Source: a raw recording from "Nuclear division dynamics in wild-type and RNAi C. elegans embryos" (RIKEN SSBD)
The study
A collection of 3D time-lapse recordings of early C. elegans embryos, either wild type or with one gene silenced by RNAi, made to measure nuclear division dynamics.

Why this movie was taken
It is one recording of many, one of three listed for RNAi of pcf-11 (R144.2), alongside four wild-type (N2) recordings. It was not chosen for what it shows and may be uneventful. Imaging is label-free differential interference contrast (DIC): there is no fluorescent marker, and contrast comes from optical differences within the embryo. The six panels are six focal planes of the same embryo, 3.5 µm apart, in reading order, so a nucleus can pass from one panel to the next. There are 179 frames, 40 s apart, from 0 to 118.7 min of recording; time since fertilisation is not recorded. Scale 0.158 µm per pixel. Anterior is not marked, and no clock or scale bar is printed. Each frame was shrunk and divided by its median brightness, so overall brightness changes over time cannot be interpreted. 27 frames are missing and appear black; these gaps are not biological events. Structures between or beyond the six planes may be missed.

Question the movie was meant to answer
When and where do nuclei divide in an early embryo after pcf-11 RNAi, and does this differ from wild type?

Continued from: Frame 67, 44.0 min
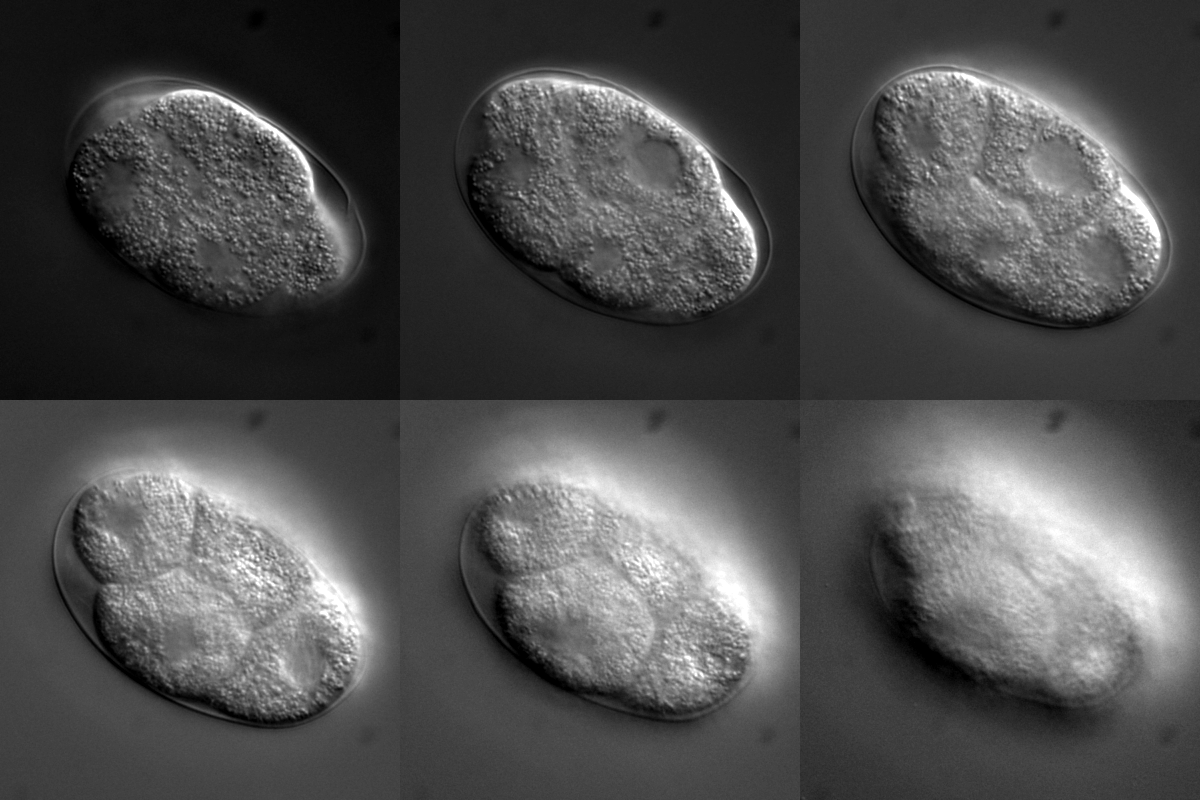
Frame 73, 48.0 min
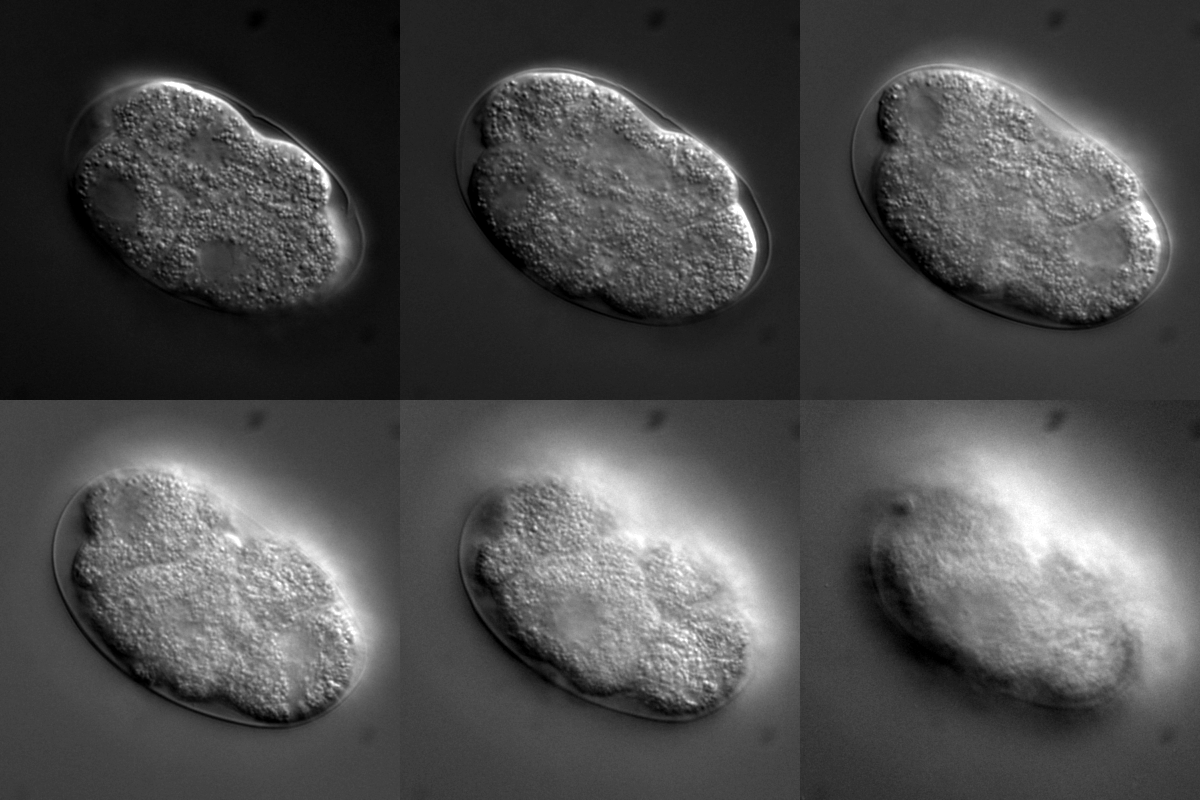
The two AB daughters have finished nuclear division almost together, and EMS has followed. By 46.0 min ABa's free side is newly notched. By 48.0 min smooth discs are re-forming in pairs: one shallow and one deep in both ABa and ABp. The spindles therefore separated nuclei largely along the viewing axis, fitting wild-type left–right divisions of ABa and ABp, though DIC does not show whether abscission is complete.

EMS's crisp nucleus blurs into a broad granule-poor zone from 46.0 min. Between 47.3 and 48.0 min its free side abruptly indents midway, seen even in deep planes, probably an early cleavage furrow starting to part MS from E. P2 keeps a large, distinct nucleus, so it remains behind.

The AB pair has thus led and EMS has followed within about 3 min, with P2 still waiting. In wild type, the same AB–EMS–P2 staircase grows from the unequal sharing of cell-cycle regulators at the first division. pcf-11 RNAi has evidently preserved it so far.

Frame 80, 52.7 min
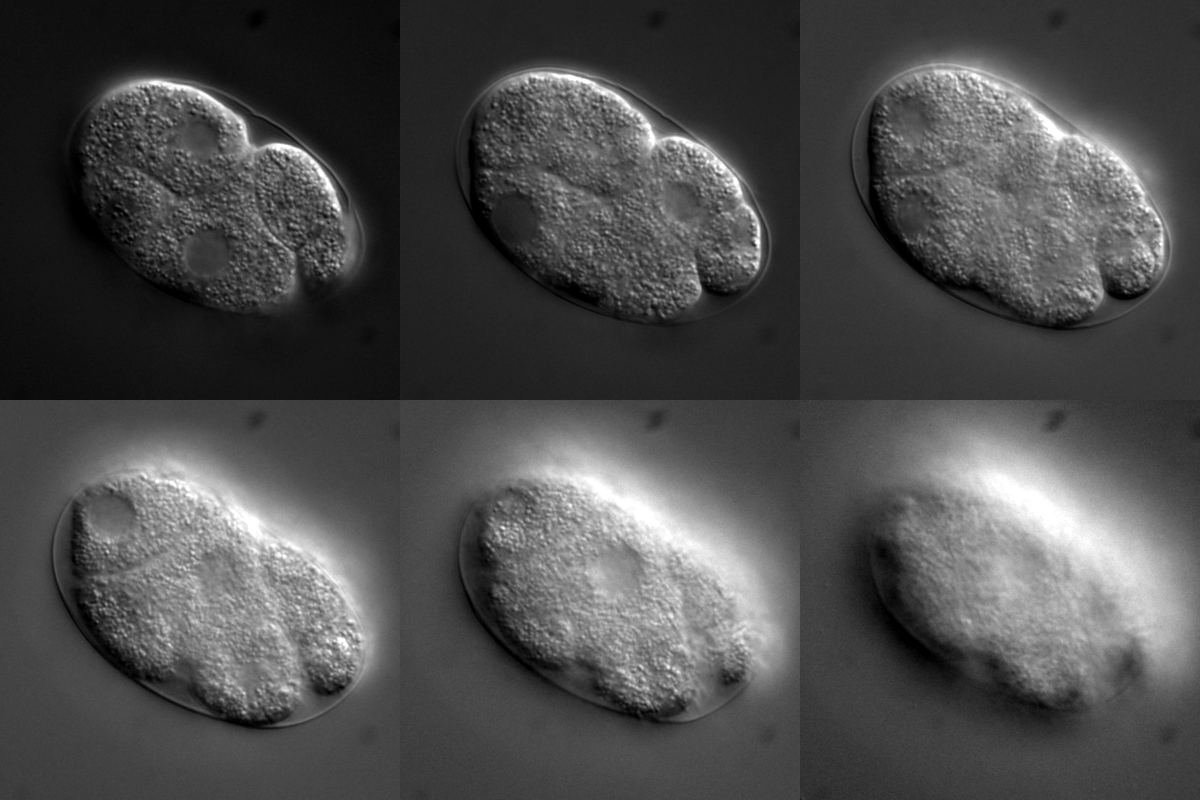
The embryo is reaching the eight-cell stage as EMS and then P2 divide. EMS's furrow deepened sharply by 48.7 min, and by 49.3 min boundaries in several planes set E off from MS, although a residual bridge cannot be excluded. Smooth discs mark MS by 49.3 min and E by 52.0 min, so both nuclei are re-forming. The paired AB-daughter nuclei also become larger and crisper, as expected in early interphase.

P2 kept a broad clear zone, which shifted inward by 50.7 min. By 52.0 min a deep cleft cuts off a small rounded cell beside E, probably P3, leaving a larger presumptive C on the opposite, presumed dorsal side. In wild type, P2 likewise divides unequally and leaves P3, the germline cell, next to E. The C and P3 nuclei are still indistinct and abscission is unproven, so this is probably telophase. P2's furrow follows EMS's by roughly 3–4 min, extending the AB–EMS–P2 order despite pcf-11 RNAi.

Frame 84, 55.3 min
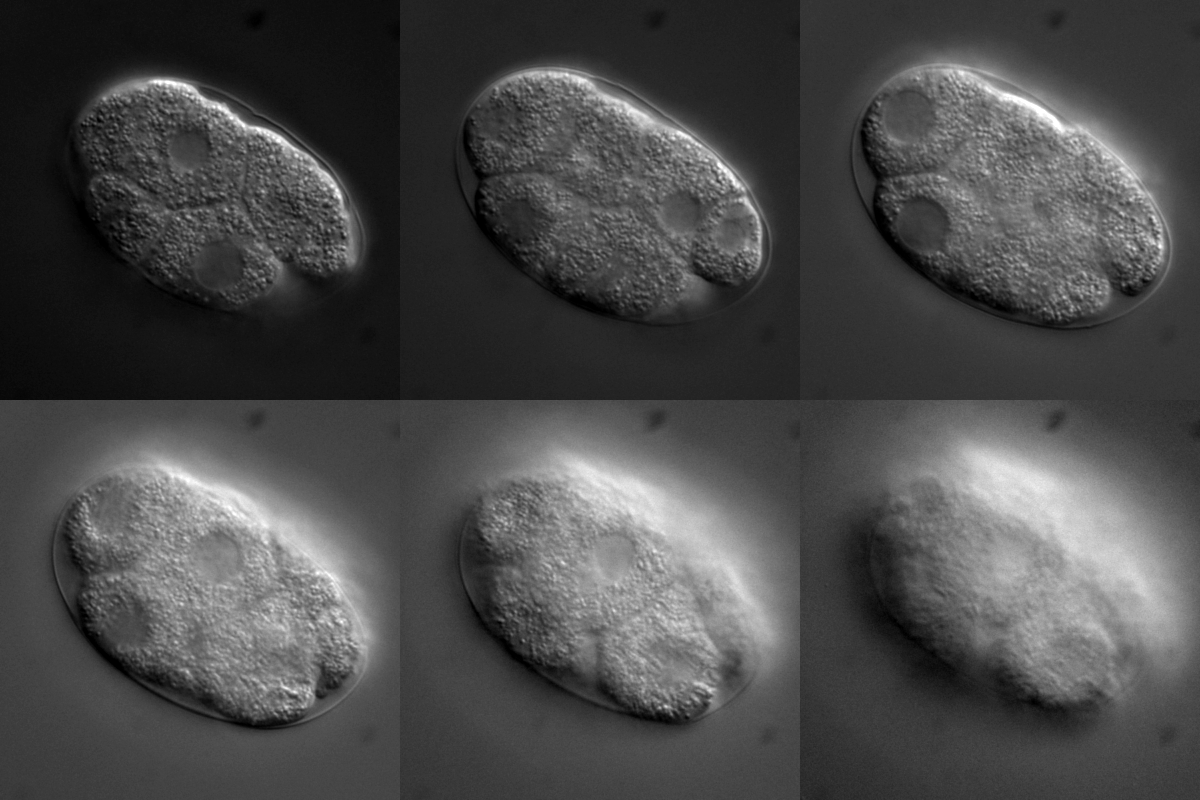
The embryo has settled into an eight-cell stage, with P2's daughters leaving mitosis and the cells packing together. P3's clear zone resolves by 54.7–55.3 min into a small, distinct disc in the second plane, so its nucleus has re-formed. C's broader clear zone, obvious in the fourth plane at 53.3 min, is strongest in the two deepest by 54.7 min; its nucleus is probably re-forming too, but blur hides the envelope.

The deep MS–E cleft flattens mainly between 53.3 and 54.0 min, probably as cortical tension relaxes after cytokinesis and adhesion widens the contact. The ABa-daughter nuclei, previously about two planes apart, now both lie sharpest in the third, one having moved shallower and the other deeper. With C sinking and P3 rising, this suggests cell rearrangement, perhaps with some rolling of the embryo.

The four AB-descendant nuclei remain distinct, so they show no mitotic entry yet. pcf-11 RNAi has not prevented nuclear re-formation or close packing here.

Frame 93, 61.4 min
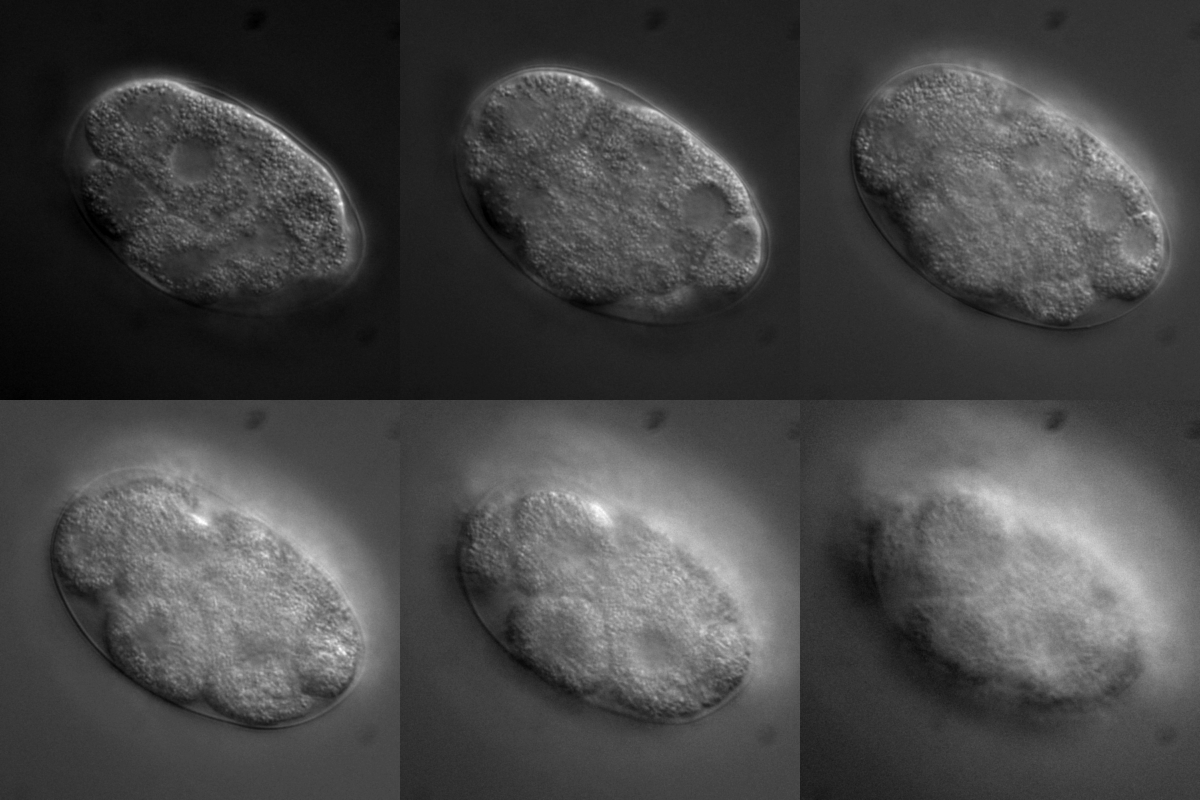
The four AB descendants are dividing as a cohort, while MS, E, C and P3 stay in interphase. The AB nuclei were still crisp at 56.0 min. By 59.4 min, diffuse granule-poor zones had largely replaced them; one is elongated in the middle planes beneath MS and probably marks a spindle. Recording gaps hide exact mitotic entry. Between 60.0 and 61.4 min the anterior cells round up, and new clefts and boundaries appear in the deeper planes, probably from cleavage furrows. Daughters cannot yet be paired securely, and complete abscission is unproven.

MS, E and P3 retain distinct nuclei. C's blurred zone becomes a clear disc by 60.0 min, supporting nuclear re-formation. E and P3 lie about a plane deeper at the end, probably because the dividing AB cells push neighbours or the embryo rolls.

This AB round begins some 12 min after the last one finished, so lineage-specific timing persists here despite pcf-11 RNAi.

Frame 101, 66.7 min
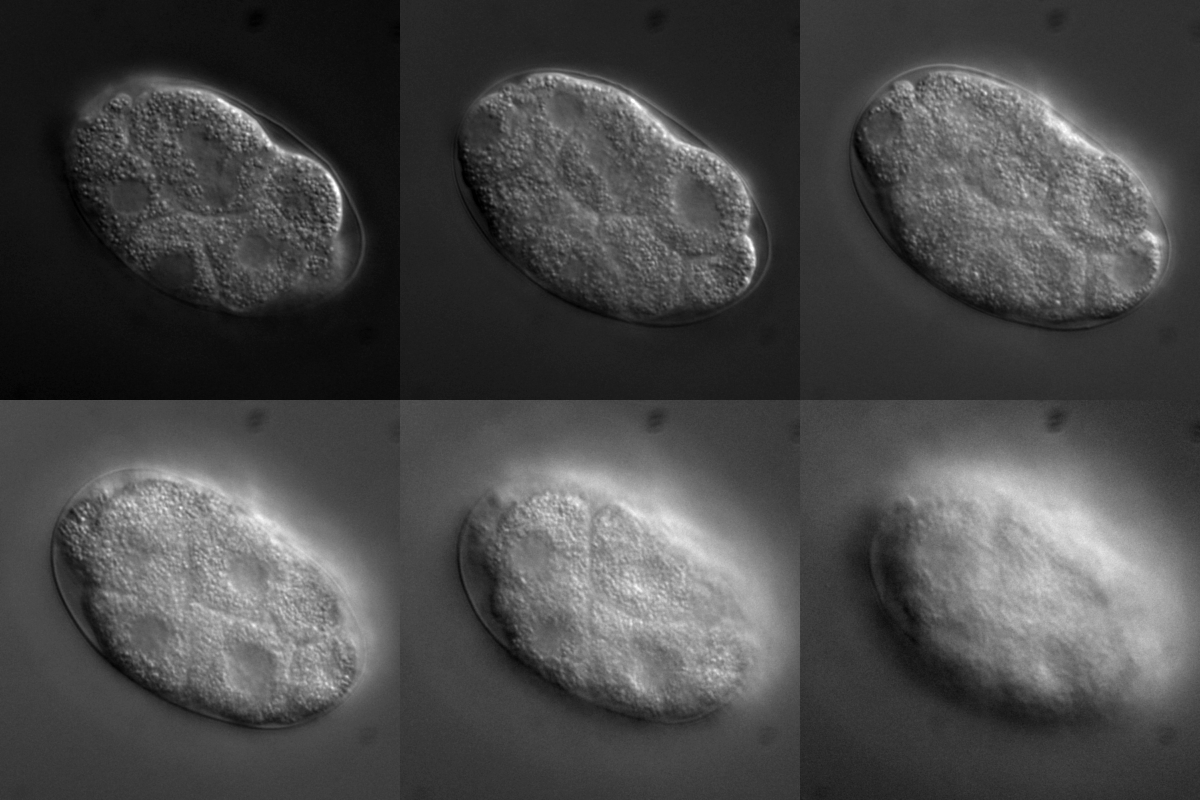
The four AB descendants have largely finished dividing, taking the embryo to about twelve cells, and MS is now probably entering mitosis. Smooth discs reappear among the AB daughters from 64.0 min in the anterior upper planes, and by 66.7 min they lie at several depths, so nuclei are re-forming. A boundary first hinted at in the deeper planes at 63.4 min now stands as a straight wall between two AB-lineage cells, although this does not prove abscission throughout.

MS's crisp disc has given way to a larger, vaguer granule-poor zone, consistent with envelope breakdown about 18 min after EMS cleaved. E keeps a large, distinct nucleus, and P3 and C keep theirs, so they remain behind, as in wild type.

The MS–E cleft reopens by 66.0 min and E bulges beside P3. Rising cortical tension during MS rounding may contribute, along with crowding by the new AB cells; there is no cleavage furrow in MS yet. The wild-type-like sequence still holds under pcf-11 RNAi.

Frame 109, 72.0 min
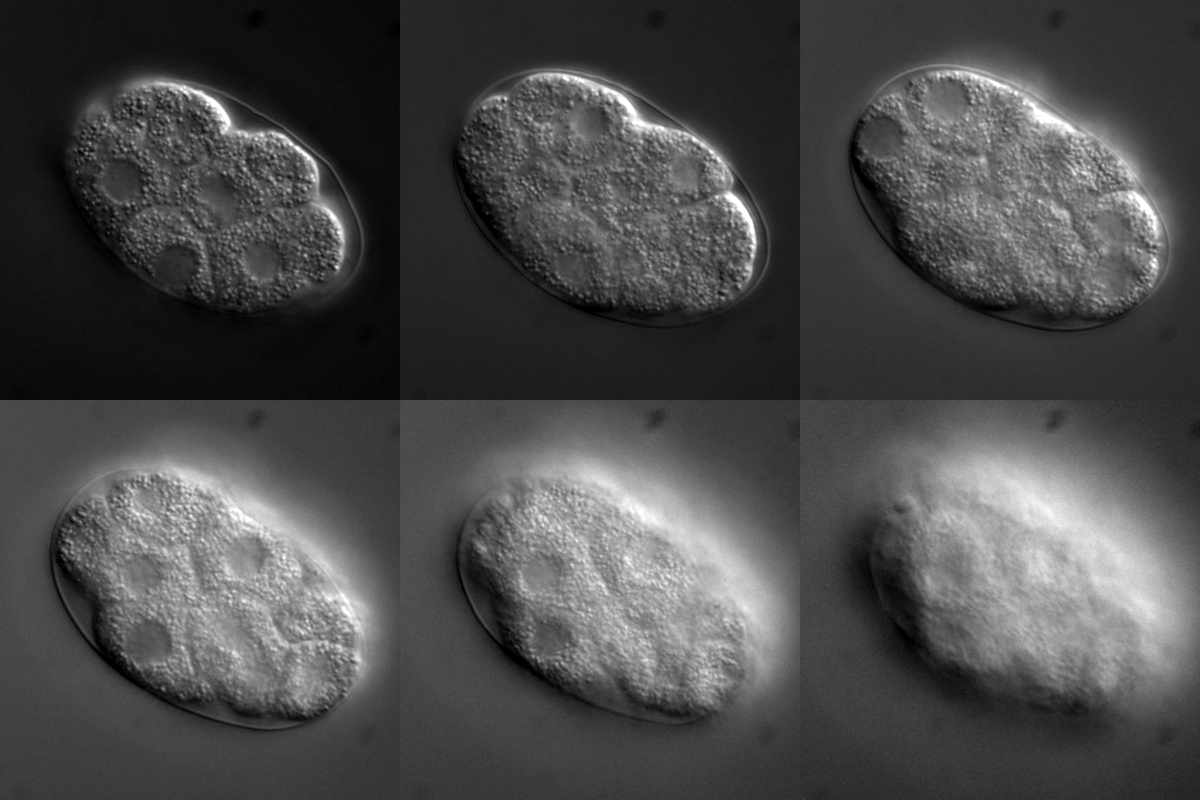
The embryo is moving from about twelve to fourteen cells as MS and then E divide. MS's large granule-poor zone is replaced by two smooth discs, one under the anterior flank and one nearer the embryo's midline in the shallowest plane, now distinct, so its daughter nuclei are re-forming. The flank cleft deepens and shifts anteriorly by 68.7 min; it could be MS's furrow or the MS–E cleft displaced as E stretches.

E's nucleus loses definition by 68.7 min as its flank smooths. At 69.4 min a new notch cuts E's formerly convex side, probably parting Ea from Ep, about 21 min after EMS cleaved. A disc now marks the anterior daughter, while another clear area lies beside P3's persistent nucleus.

C's crisp nucleus fades into a vague zone by 72.0 min, probably mitotic entry. The AB descendants remain in interphase.

In wild type, Ea and Ep then take 40–42 min to divide against 22–24 min for the MS daughters (PMC4152275) and ingress. The long cycle needs high embryonic transcription of the mitotic inhibitor wee-1.1 in E, so their next division is a sharper test of pcf-11 loss.

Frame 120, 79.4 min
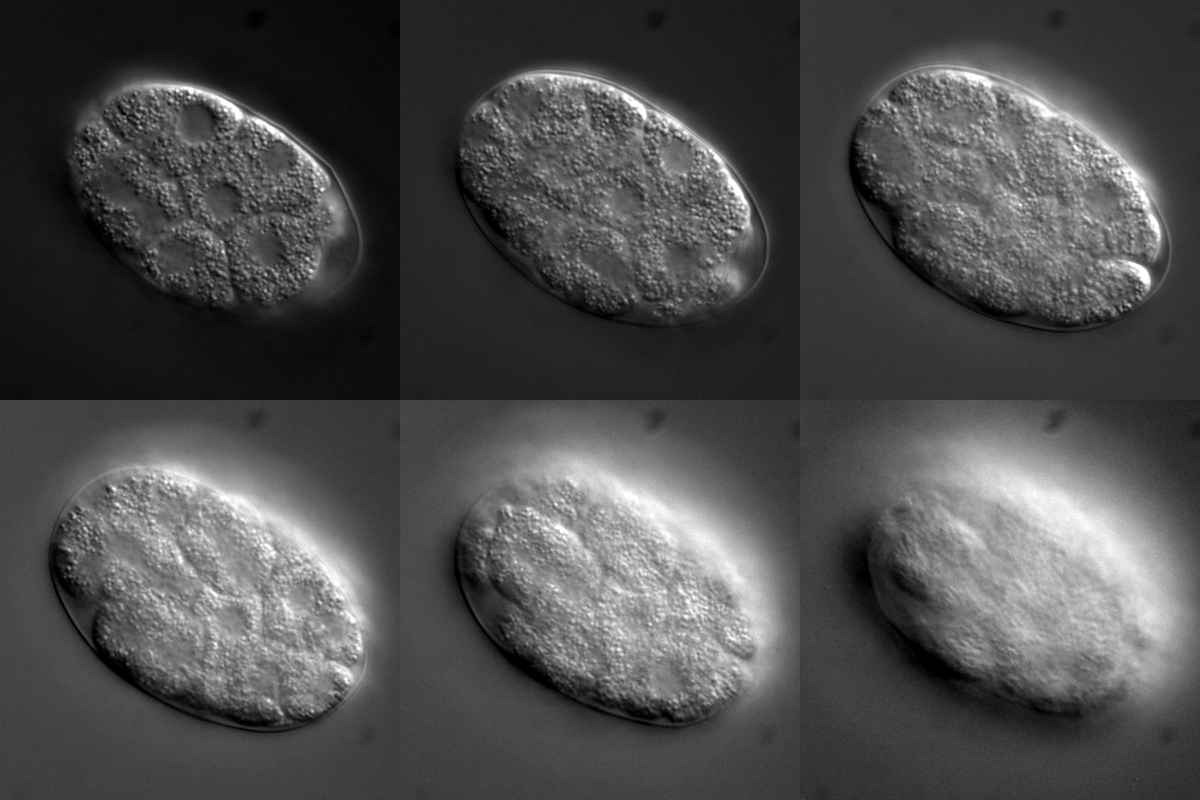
The embryo's AB lineage is entering its next cohort division, while a posterior cell, probably P3, is cleaving. Several AB nuclei are still distinct at 74.7 min, but fade into granule-poor zones by 76.7 min, when the deep anterior cells round up behind sharp boundaries. By 79.4 min one rounded anterior cell has become longer and less regular, probably in anaphase or early cleavage. The cohort thus divides roughly 16–18 min after its last round, a longer cycle than the preceding one, as expected in wild type.

C has probably cleaved first: a dorsal notch appears in a deep plane at 74.7 min, though its daughters remain hard to trace. P3's disc then fades, the posterior edge notches at 78.0 min, and a deep cleft sets off a small rounded cell by 79.4 min. This is probably P3 making D and P4; which is which remains uncertain.

Ea and at least one presumed MS daughter keep nuclei. The flank clefts flatten by 76.7 min, probably as post-cleavage tension relaxes. Ea's interphase is too short so far to test the E-cycle delay under pcf-11 RNAi.

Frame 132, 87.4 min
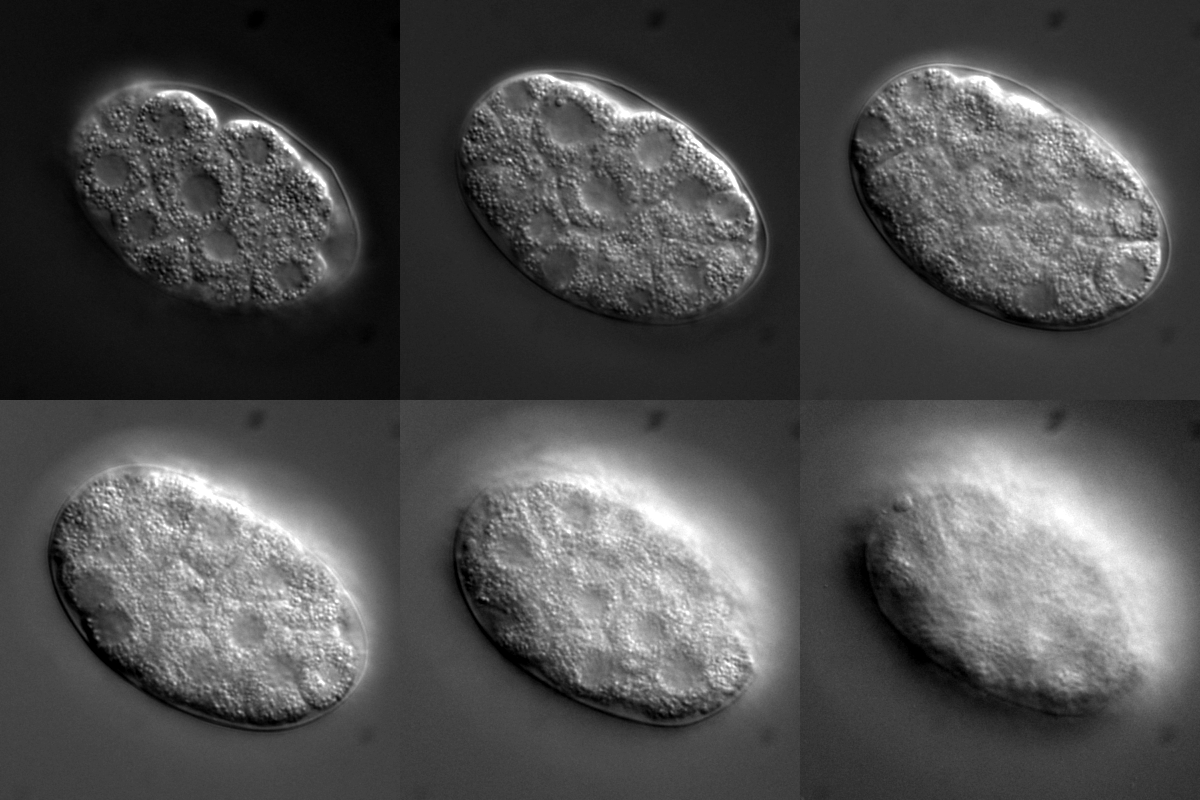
The AB descendants have largely completed their cohort division and re-entered interphase, so the embryo is probably at about the 24-cell stage. Cells whose clear zones had faded by 80.7 min give way to smaller cells with smooth discs, visible at several depths from about 83 min and crisp by 87.4 min. The rounded deep anterior cell also flattens, fitting falling mitotic tension. At the posterior, the small presumptive P3 daughter regains a distinct nucleus and packs against its neighbour along a straight wall.

The two presumed MS daughters, one at the flank and one inside, keep their nuclei throughout, and these look larger and sharper by 86.0 min, probably in late interphase. Ea also remains in interphase about 18 min after E cleaved, but this is not yet long enough to prove the wild-type delay.

A cleft between Ea and the flank MS daughter deepens from about 83 min. Intact nuclei argue against cytokinesis; cortical contraction or crowding is likelier. Ea still bulges at the surface, so ingression is not evident.

